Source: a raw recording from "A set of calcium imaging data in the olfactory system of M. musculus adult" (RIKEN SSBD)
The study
In vivo two-photon GCaMP imaging (Olympus FV1000) of the adult mouse olfactory system, from sensory neurons to mitral/tufted (M/T) cells, comparing activity during nasal airflow and during odors at several dilutions.

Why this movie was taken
It is one trial of a concentration series (amyl acetate, ethyl hexanoate, blanks) in a tracheotomized mouse; here amyl acetate 1:2700 (read from the file label). GCaMP3 (brighter when calcium rises) is in M/T cells, inferred to be dendrites in glomeruli. Artificial sniffing, one cycle per 0.6 s (inferred). Odor onset is not recorded; about 55 s is inferred from other trials of the series, and offset is unknown. Both panels show the same 501 x 24 µm strip, 0.66 µm per displayed pixel. Top: gray fluorescence, fixed contrast. Bottom: dF/F against the 48-53 s mean: black no change, red +30%, yellow +80%, white +150% or more, blue -25%, cyan -50%. 198 frames, 0.111 s apart, each the mean of 3 scans, cover 48.0-69.8 s of a 73 s recording. Smoothed; no motion or bleaching correction; detector offset not subtracted.

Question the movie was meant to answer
Does fluorescence along the strip change around odor delivery or with the sniff cycle, and if so where, when and in which direction?

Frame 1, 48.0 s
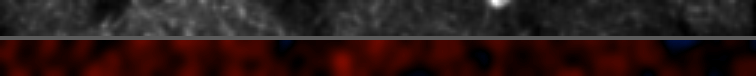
Mitral and tufted cells, the output neurons of the olfactory bulb, each send an apical dendrite into one glomerulus, where axons of sensory neurons sharing one odorant receptor excite it with glutamate. Periglomerular and short-axon cells shape that drive, partly by inhibition. Spikes and synaptic input let calcium into the dendritic tuft, and GCaMP3 reports it with a lag of tenths of a second. In other work, airflow alone can drive some sensory neurons mechanically, so the M/T cells may already follow the imposed sniffs before amyl acetate arrives. The trial asks which glomeruli the odor then excites, suppresses or shifts in sniff timing.

The strip is long enough to cross several glomeruli. Fine, tangled labelled processes fit dendritic neuropil, with dimmer gaps that are probably glomerular borders or vessels. One very bright compact body may be a heavily expressing soma or thick dendrite; its brightness alone does not mean it is active.

The network is now in its pre-odor state. Calcium signal sits slightly above the baseline mean along most of the strip, and a small patch near the middle is higher, at roughly 20%. This could be a sniff phase, ongoing activity, early bleaching or noise; one frame cannot separate them.

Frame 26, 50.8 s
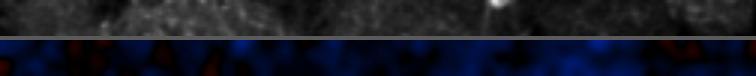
The M/T dendrites are not resting at a steady level before the odor: their calcium follows the imposed sniffs. In the broad, strongly labelled tuft the signal peaks about 10% above baseline at 48.6, 49.1, 49.7 and 50.3 s and falls to about -10% between, reaching -14% at 50.7 s, one cycle per 0.6 s. The near-end territory, the one beside the bright body and the weakly labelled one beyond it rise and fall almost together with the tuft, at roughly half its size. Only the far-end territory keeps another time: it is lowest at 49.0 s while the tuft is climbing and highest at 49.3 s, about 0.2 s after the tuft's peak.

So regular a rhythm argues against noise or bleaching, and the far end's opposite state argues against a laser or detector fluctuation. The labelled processes keep their places, so sideways tissue motion is unlikely, though movement in depth with each sniff is not excluded.

The likely source is airflow, which imposes a respiratory rhythm on M/T cells in rats, perhaps through mechanically sensitive receptor neurons [PMC3027679]. The far-end delay may come from its receptors or from early local inhibition.

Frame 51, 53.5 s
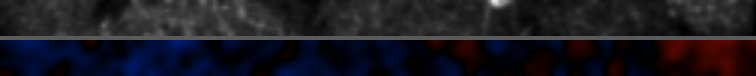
The M/T dendrites keep cycling with each sniff before the odor, with unchanged size and order. The broad, strongly labelled tuft peaks about 10% above baseline at 50.9, 51.5, 52.1, 52.6 and 53.3 s and falls to about -11% between. The near-end territory moves with it, the one beside the bright body follows within about 0.05 s and the weakly labelled one within about 0.1 s. The far-end territory peaks roughly 0.2 s after the tuft, so it is about 7% above baseline now while the tuft is falling.

Repetition over about nine sniffs without amplitude growth strengthens the case for airflow-driven sensory input and makes slower ongoing activity unlikely as the main cause. Four territories sharing nearly one phase fit a common airflow signal reaching many receptors; the delayed far end needs a different receptor response, a different position in the nose, or early inhibition followed by release. Small movement in depth with each sniff remains possible. The far-end rise at 53.5 s repeats its earlier swings, so it does not suggest an early odor response.

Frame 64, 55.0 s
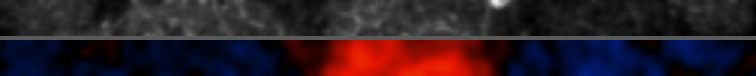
The M/T dendrites of one glomerulus have just become strongly excited, the first candidate odor response. Calcium signal in the territory between the dark gap and the bright body sits just below baseline at 54.9 s, then reaches about 25% above it by 55.0 s. Its processes brighten in place and the rise stops near the territory's borders, which fits shared sensory input to one glomerulus better than tissue motion.

Before this, the same territory rose by only about 5% in each sniff, together with the broad tuft, as at 54.0 and 54.5 s, falling between. Now it jumps while the tuft stays slightly low, so its activity has grown several-fold and separated from its neighbor's.

Amyl acetate, expected around now, has probably begun driving its receptors. The peak is far larger than any of the preceding airflow responses, though one sniff cannot show that it will last. The neighbors are no lower than in earlier troughs, so this does not show odor-evoked inhibition.

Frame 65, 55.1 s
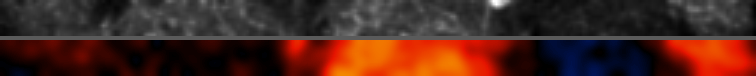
A second glomerulus has joined the response: the M/T dendrites of the far-end territory go from about 5% below baseline to roughly 35% above it in a single 0.11 s step, about three times their largest earlier swing. So fast a rise in GCaMP3 signal probably reflects a synchronized burst of sensory input and M/T spiking. The glomerulus beside the bright body, already active at 55.0 s, climbs further to about 45%, so it leads by roughly one frame.

The weakly labelled territory between them stays about 5% low, and the broad tuft only returns to near baseline. Processes in both active territories brighten in place, which argues against motion or a laser fluctuation.

Two separated glomeruli far exceeding their pre-odor range strengthen the case for amyl acetate arriving. The lag could reflect receptor sensitivity or each glomerulus's sniff phase: before the odor, too, the far end followed its neighbors. The low territory remains within its earlier range, so odor-evoked inhibition is still not shown.

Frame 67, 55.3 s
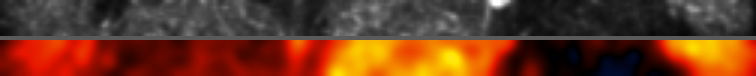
The odor response now involves a third glomerulus: the M/T dendrites at the near end of the strip, beyond the broad tuft, rise from about 6% at 55.1 s to 16% at 55.2 s and nearly 30% now. They follow the first two by one or two frames, all within part of one 0.6 s sniff, so the order could reflect receptor sensitivity, airflow phase or local inhibition.

The far-end dendrites make most of their gain by 55.2 s, reaching about 60%, then level off. The glomerulus beside the bright body climbs more slowly, to just over 60%. The plateau may mean the far-end input burst is waning while GCaMP3 still reports the accumulated calcium.

The broad tuft reaches about 14%, a little above its pre-odor peaks, at a moment when its sniff response would normally be falling, so it may be starting to join. The weakly labelled territory returns from about -5% to baseline, so its dip looks like a sniff trough rather than sustained odor-evoked inhibition. Such unequal responses suggest receptor-specific drive, with amyl acetate the likeliest source, though later sniffs must show whether it persists.

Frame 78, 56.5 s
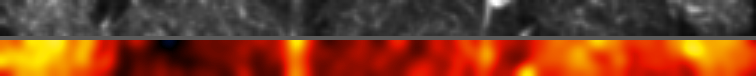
The odor response now splits into transient and sustained forms, with M/T dendrites following individual sniffs. In the glomerulus beside the bright body, calcium signal peaks near 90% at 55.5 s, falls to about 40% by 56.0 s, rebounds only to about 50% at 56.2 s, then drops to roughly 20%. A second, weaker peak 0.6 s later suggests that the next sniff drives it less, probably through local inhibition, transmitter depletion or receptor adaptation.

The broad tuft is excited too, briefly: it peaks at about 21% at 55.5 s and 29% at 56.1 s, more than double its pre-odor peaks, and is back near 12% now. The weakly labelled glomerulus is recruited late: near baseline at 55.5 s, almost 40% at 55.7 s and about 46% now, as its fine processes brighten. Lower receptor affinity or early inhibition could delay it. The near-end dendrites climb to about 70% and hold.

The far-end dendrites dip to about 45% at 55.4 s, then peak near 94% at 55.7 s and again, lower, at 56.3 s. The 55.3 s plateau was therefore the end of one sniff's burst, with waning input between sniffs. Activity lasting past one sniff strengthens the case for amyl acetate.

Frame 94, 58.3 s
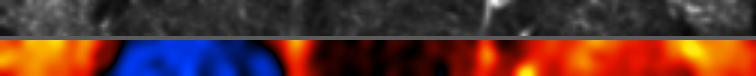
The M/T dendrites of the broad tuft have gone from brief excitation to suppression, the first convincing negative response. Their calcium signal slides from about 12% above baseline at 56.5 s to zero at 57.1 s, -11% at 57.7 s and about -16% now, with small recoveries between. It fills the territory and stops at its borders while other glomeruli stay raised, so bleaching or a laser change is unlikely. Periglomerular or short-axon cell inhibition could cause this, as could reduced sensory input; elsewhere, suppressed M/T calcium nearly always came with less glutamate signal on the dendrites [PMC8059884].

Sniff-locked activity continues. The glomerulus beside the bright body peaks at about 24% at 57.4 s and 18% at 58.0 s, sitting near 5% between. The far-end and weakly labelled dendrites trail it by 0.15-0.2 s, their peaks falling slowly to about 65% and 40%. The weakly labelled ones ran almost level with it before the odor. Against the pre-odor sniff rhythm, the glomerulus beside the bright body and the far-end one now peak roughly 0.1 s early and the weakly labelled one slightly late, so the odor changes sniff timing as well as size.

The near-end dendrites settle to about 55% with little rhythm, perhaps through adaptation, inhibition or weakening odor.

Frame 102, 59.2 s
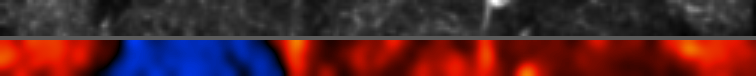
The M/T dendrites keep following single sniffs while most of the excitation fades. The glomerulus beside the bright body falls to baseline at 58.4 s, jumps to about 15-17% by 58.6 s, falls back, and returns to about 17% at 59.2 s, one 0.6 s sniff later. Its peaks have stopped shrinking, though they remain larger than its 5% airflow peaks before the odor. The far-end dendrites peak next, near 63% at 58.7 s, and the weakly labelled ones about a frame later, keeping their lag of 0.15-0.2 s, probably from slower receptor activation or local inhibition.

From 58.8 to 59.2 s these two drop to about 30% and 14%, partly a sniff trough; the near-end dendrites slide from about 54% at 58.3 s to about 30% with little rhythm, suggesting adaptation or weakening odor.

The broad tuft stays between -13 and -20%, easing slightly with its neighbor's peaks. Its own sniff swing has shrunk to roughly a quarter of its pre-odor size. Its suppression has not weakened in step with the others' excitation, so it may depend on slower inhibition, strongly active glomeruli outside the strip, or lost sensory drive.

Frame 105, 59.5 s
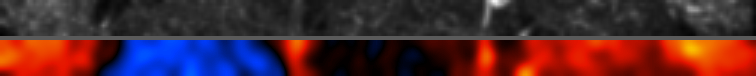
The M/T dendrites pass through the second half of another sniff, with calcium handed from the early-phase glomerulus to the late-phase ones. The glomerulus beside the bright body falls steadily from about 17% to baseline in 0.3 s. Since GCaMP3 itself decays slowly, its drive has probably almost stopped for this part of the cycle. Meanwhile the far-end dendrites rebound from about 30% to over 50% at 59.4 s, then fall to about 40%, and the weakly labelled ones climb from 14% to nearly 30% and start down. This repeats the 0.2 s lag and shows that their low values at 59.2 s were largely a sniff trough.

The broad tuft deepens slightly, from -16% to about -21%, as its early-phase neighbor falls. Moving together, both may keep a weak early sniff input, or be inhibited by circuits that late glomeruli recruit. The near-end dendrites hold at 30-35%, so their slide has paused. Odor drive probably persists, though weaker.

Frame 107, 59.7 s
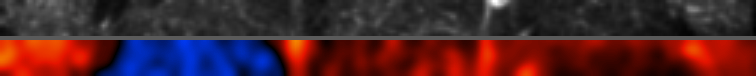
A new sniff has probably begun, and M/T dendrites in the glomerulus beside the bright body answer with another synchronized burst. Their calcium signal sits at baseline through 59.6 s, then jumps to about 14% in one 0.11 s step as fine processes brighten in place, on the way to a peak roughly 0.6 s after the one at 59.2 s. The abrupt rise, against the earlier 0.3 s fall, fits brief sensory input followed by slower calcium clearance and GCaMP3 decay.

The late-phase dendrites are already declining at 59.6 s: from their 59.4 s peaks, the far-end signal falls from about 53% to 27% and then 23% at 59.7 s, and the weakly labelled one from nearly 30% to about 11%. Because this starts before the early glomerulus fires, inhibition from that glomerulus is unlikely to begin it; waning sensory input is simpler.

The broad tuft eases to about -15% with its neighbor's rise, supporting a shared early input beneath its suppression. The near-end dendrites hold near 30%, with no clear sniff rhythm.

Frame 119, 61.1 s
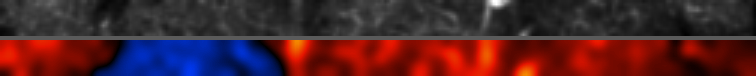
The M/T dendrites complete roughly two more sniff cycles with their phase order intact, while slow excitation wanes. The glomerulus beside the bright body peaks near 20% at 60.4 and 61.1 s and returns to about baseline at 60.2 and 60.8 s. Its peaks no longer shrink, so it has settled for now into a steady response per sniff, still well above what airflow alone gave before the odor.

The far-end dendrites peak at about 56% at 60.0 s and 46% at 60.6 s, continuing a decline from about 70% three seconds earlier, so their odor response was already weakening. They then fall to about 20% at 60.8 s and 10% at 61.1 s, their lowest since the response began. The weakly labelled dendrites share those peaks, at nearly 30%, but sit near 20% now, so the fall looks specific to the far-end glomerulus. Receptor adaptation, inhibition or fading odor could cause it; the next sniff should help show whether it is only a deep trough.

The near-end dendrites slide from just over 30% to about 20%, while the broad tuft stays suppressed at -13 to -22%, easing with its neighbor's peaks. Suppression still does not fade with excitation.

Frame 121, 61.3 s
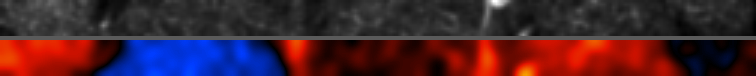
The far-end M/T dendrites appear to drop out of the sniff response. Their earlier peaks at 60.0 and 60.6 s put the next one near 61.2 s, yet their calcium signal keeps falling, from about 10% to just below baseline. The weakly labelled dendrites, which had shared those peaks, still rise on time, from 15-20% to 25-30%. Airflow and late-phase input have therefore not stopped generally. This weakens the idea that the far-end fall at 61.1 s was only a deep trough and favors loss of its odor drive, by odor fading below what its receptors detect, by adaptation or by local inhibition. A delayed burst remains possible, and the signal is only back in its pre-odor range, so suppression is not shown.

The glomerulus beside the bright body falls from about 20% to 5-10%, its usual decay between early bursts. The broad tuft deepens with it, from about -15 to just beyond -20%, while the near-end dendrites hold at 20-30%.

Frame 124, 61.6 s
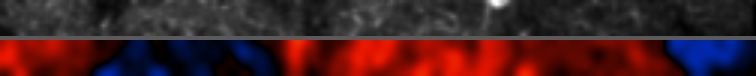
The M/T dendrites of the broad tuft are escaping much of their suppression. Their calcium signal bottoms near -25% at 61.4 s, then climbs to about -12% at 61.5 s and -5 to -8% now, well beyond the earlier sniff-linked recoveries to about -15%. The tuft starts rising about one frame before most of the gain in the glomerulus beside the bright body, which fires its expected sniff burst, from near baseline to 20-25%. Shared early airflow input may therefore now meet less inhibition in the tuft.

The far-end dendrites produce no delayed burst and slide to about -15%, which strengthens the case for lost odor drive. A low far end with a rising tuft resembles the pre-odor pattern, so amyl acetate may be clearing. Alternatively, the far-end glomerulus may have helped recruit the tuft's inhibition.

The weakly labelled dendrites fall from 25-30% to about 15%, their usual late-phase decline, and the near-end ones ease to about 20%. Another sniff must show whether the tuft stays released.

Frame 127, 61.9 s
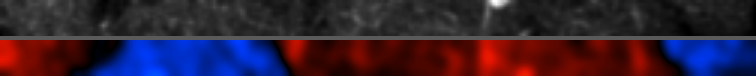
The M/T dendrites of the broad tuft again swing strongly with the sniff, although their troughs remain suppressed. Their calcium signal falls from about -3% at 61.6 s to -8% at 61.7 s, then -14% and -19% now, as labelled processes dim in place. This fall of about 16 points compares with 4-8 in recent sniffs and about 20 before the odor. Early airflow input is probably effective again while something, inhibition or reduced sensory drive, still holds the troughs down.

The glomerulus beside the bright body peaks near 27% at 61.7 s and drops to about 10%, following the tuft by about a frame.

The far-end dendrites miss a second expected late-phase peak, sinking from about -11% to -16%, while the weakly labelled ones hold at 11-14% with little rise. The near-end dendrites ease from 20% to about 12%. In a blank trial of the series, small changes that begin near 55.5 s also end near 61.5-62 s, so odor flow has probably stopped about now, and fading odor is the simplest reason for these joint changes.

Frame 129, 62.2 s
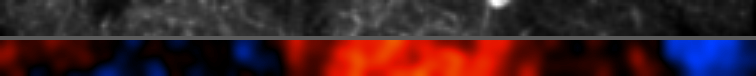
The early-phase M/T dendrites beside the bright body fire a much stronger burst than in recent sniffs, so their input is regaining strength or meeting less inhibition. In that glomerulus, calcium signal eases from about 10% to 7% at 62.1 s, then jumps to about 33% in one 0.11 s step as its fine processes brighten in place. This comes on time, a sniff after the 61.7 s peak, and already exceeds it while still rising. The steady response per sniff seen until 61.1 s has ended.

The broad tuft rises in the same step, from about -14% to -2%, the same level it reached at 61.6 s. It repeats its restored sniff response without growing, so shared airflow input alone does not explain the stronger burst next door. As amyl acetate probably clears, release from inhibition or adaptation in that one glomerulus fits better, though renewed odor drive remains possible.

The far-end dendrites stay near -18%, and the weakly labelled ones fall to about 4%, which argues against a general brightness change. The near-end dendrites ease to about 6%, consistent with waning odor.

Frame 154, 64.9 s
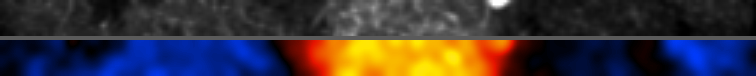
The M/T dendrites beside the bright body enter a second, sustained wave of excitation while the rest of the strip stays near or below baseline. Sniff by sniff, their calcium peaks grow from about 50% at 62.3 s to 66, 78, 89 and 96% at 64.7 s, and the troughs rise from 20% at 62.6 s to about 48% at 64.5 s. Calcium therefore no longer clears between sniffs. The bright body brightens again with this wave, as it did in the first response, so it probably belongs to a cell of this glomerulus.

The broad tuft still cycles from about -19% to just below baseline with little growth, so shared airflow input cannot explain this surge. Glomerulus-specific drive fits better: a post-odor rebound, local disinhibition or, less likely, renewed odor input. In other work a few glomerular regions (about 2%) showed OFF responses to odor [PMC3578271]. The offset here is only inferred, from the end of small blank-trial changes near 61.5-62 s.

The far-end dendrites stay near -17% with almost no sniff cycle, so they are suppressed or without airflow drive. The same territory ends the blank trial only about 3% low, so bleaching is not the cause. The weakly labelled and near-end dendrites settle a few percent below baseline, a change small enough for bleaching to contribute.

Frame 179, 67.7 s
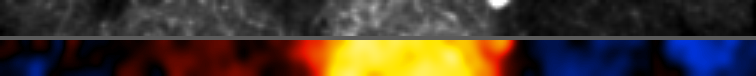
The M/T dendrites of the broad tuft are regaining their sniff response, while the glomerulus beside the bright body stops building and holds a high plateau. The tuft's calcium signal still falls to about -16% (65.0 and 66.8 s), but its peaks now pass baseline, from about 1% at 65.3 s through 3-4% to 7% now, and its latest trough is shallower, near -13%. Recovering airflow input, or weaker inhibition of it, is likely, and peaks above baseline make heavy bleaching of the tuft unlikely.

The active glomerulus cycles between about 52-58% and 90-98% without further growth, so new calcium entry probably balances clearance. A lasting disinhibition or renewed drive could sustain this; a brief post-odor rebound looks less likely.

The weakly labelled dendrites swing between baseline and about -7%, so a weak sniff input survives there. The far-end ones remain near -16%, apart from small easings to about -11% at 66.7 and 67.4 s, and so stay suppressed or short of airflow drive.

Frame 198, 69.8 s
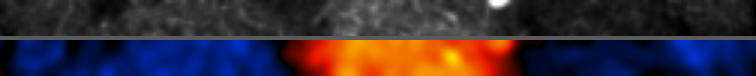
The M/T dendrites end the movie in a sniff-locked state that is stable but has not returned to its pre-odor pattern. In the glomerulus beside the bright body, calcium signal still swings from about 50-54% to 94% at 68.4 s, 90% at 68.9 s and 86% at 69.6 s, so its excitation persists and may be beginning to wane.

The broad tuft moves just ahead of it, between about 6-8% and -13 to -15%. Its swing is back to its pre-odor size, and its mean, about -3%, matches the same territory late in a blank trial, so little suppression remains. The near-end dendrites follow the tuft weakly, with peaks at baseline and troughs near -8%.

The weakly labelled dendrites cycle between about -9% and 4%, peaking at 68.5, 69.0 and 69.6 s, compatible with their later sniff phase. The far-end ones remain near -15%, easing to about -11% at 69.1 and 69.8 s, perhaps a remnant of late-phase input; in the blank this territory is only about 3% low by now. The same airflow thus ends with opposite states in different glomeruli, favoring local circuit control or receptor-specific drive over a general change; without a recorded offset the cause stays open.

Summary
Mitral and tufted cells extend dendrites into glomeruli, where sensory axons excite them and local interneurons shape that drive; GCaMP3 reports the resulting calcium. From 48 to 54.9 s every territory followed the 0.6 s sniff, by about 11% either side of baseline in the broad tuft and 5-6% elsewhere; four moved almost together and the far end about 0.2 s later. At 55.0-55.3 s the glomerulus beside the bright body, the far-end glomerulus and the near-end one were excited in succession; the first two reached 90-95% by 55.5-55.7 s. The broad tuft rose briefly to 29% at 56.1 s and the weakly labelled glomerulus joined at 55.7 s. The tuft then sank to about -16% by 58.3 s. Most excitation waned while sniff-locked peaks continued. The far-end glomerulus lost its excitation around 61 s and stayed near -16%. From 62.2 s the glomerulus beside the bright body entered a second wave, cycling at about 50-98% from 64.5 s to the end, while the tuft regained its full sniff response.

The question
Largely answered. Fluorescence changes near the inferred odor onset, in both directions and by glomerulus: 55.3 s shows excitation in three territories, 59.5 s a suppressed tuft beside active neighbors. Sniff cycling is present throughout, as at 48.6, 49.1, 49.7 and 50.3 s in the tuft. The odor also shifts timing: against the pre-odor rhythm, the glomerulus beside the bright body and the far-end one peak about 0.13 s earlier and the weakly labelled one about 0.05 s later. An amyl acetate 1:8100 trial repeats this sequence and these shifts. A blank trial keeps the sniff cycle with steady phases and no response beside the bright body; only small changes (tuft about +5%, far end about -15%) appear between roughly 55.5 and 61.5-62 s. The odor, rather than airflow alone, therefore probably caused the large changes, and probably ended near 61-62 s; valve and airflow records are missing. Late blank signal stays within about 4% of baseline, so bleaching is small. Percentages probably understate the true changes, because the detector offset was not removed.

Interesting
1. One glomerulus responds twice: it falls nearly to baseline by 58.3 s, then peaks at 96% by 64.7 s while its neighbors do not. The wave, certain here and repeated at 1:8100, starts about when odor flow probably ends, so a post-odor rebound or disinhibition is likelier than renewed drive; confidence in the cause is moderate. Varying odor duration with recorded odor concentration would test it.

2. The far-end glomerulus switches from strong excitation to lasting signal below baseline around 61.3 s and nearly loses its sniff cycle. The blank ends only about 3% low there, so bleaching is not the cause. Delayed inhibition or lost airflow drive is plausible; elsewhere, suppressed M/T calcium nearly always came with less glutamate signal [PMC8059884]. Imaging sensory axons alongside M/T dendrites, with GABA receptors blocked, could separate them.

3. The tuft is excited briefly, then suppressed with its sniff swing cut to about a quarter, and its swing returns abruptly at 61.5-61.6 s. The odor may silence its airflow input or inhibit its cells; the movie cannot say which. Confidence in the sequence is high. Changing or stopping the airflow during odor, with faster imaging and motion correction, would test this.

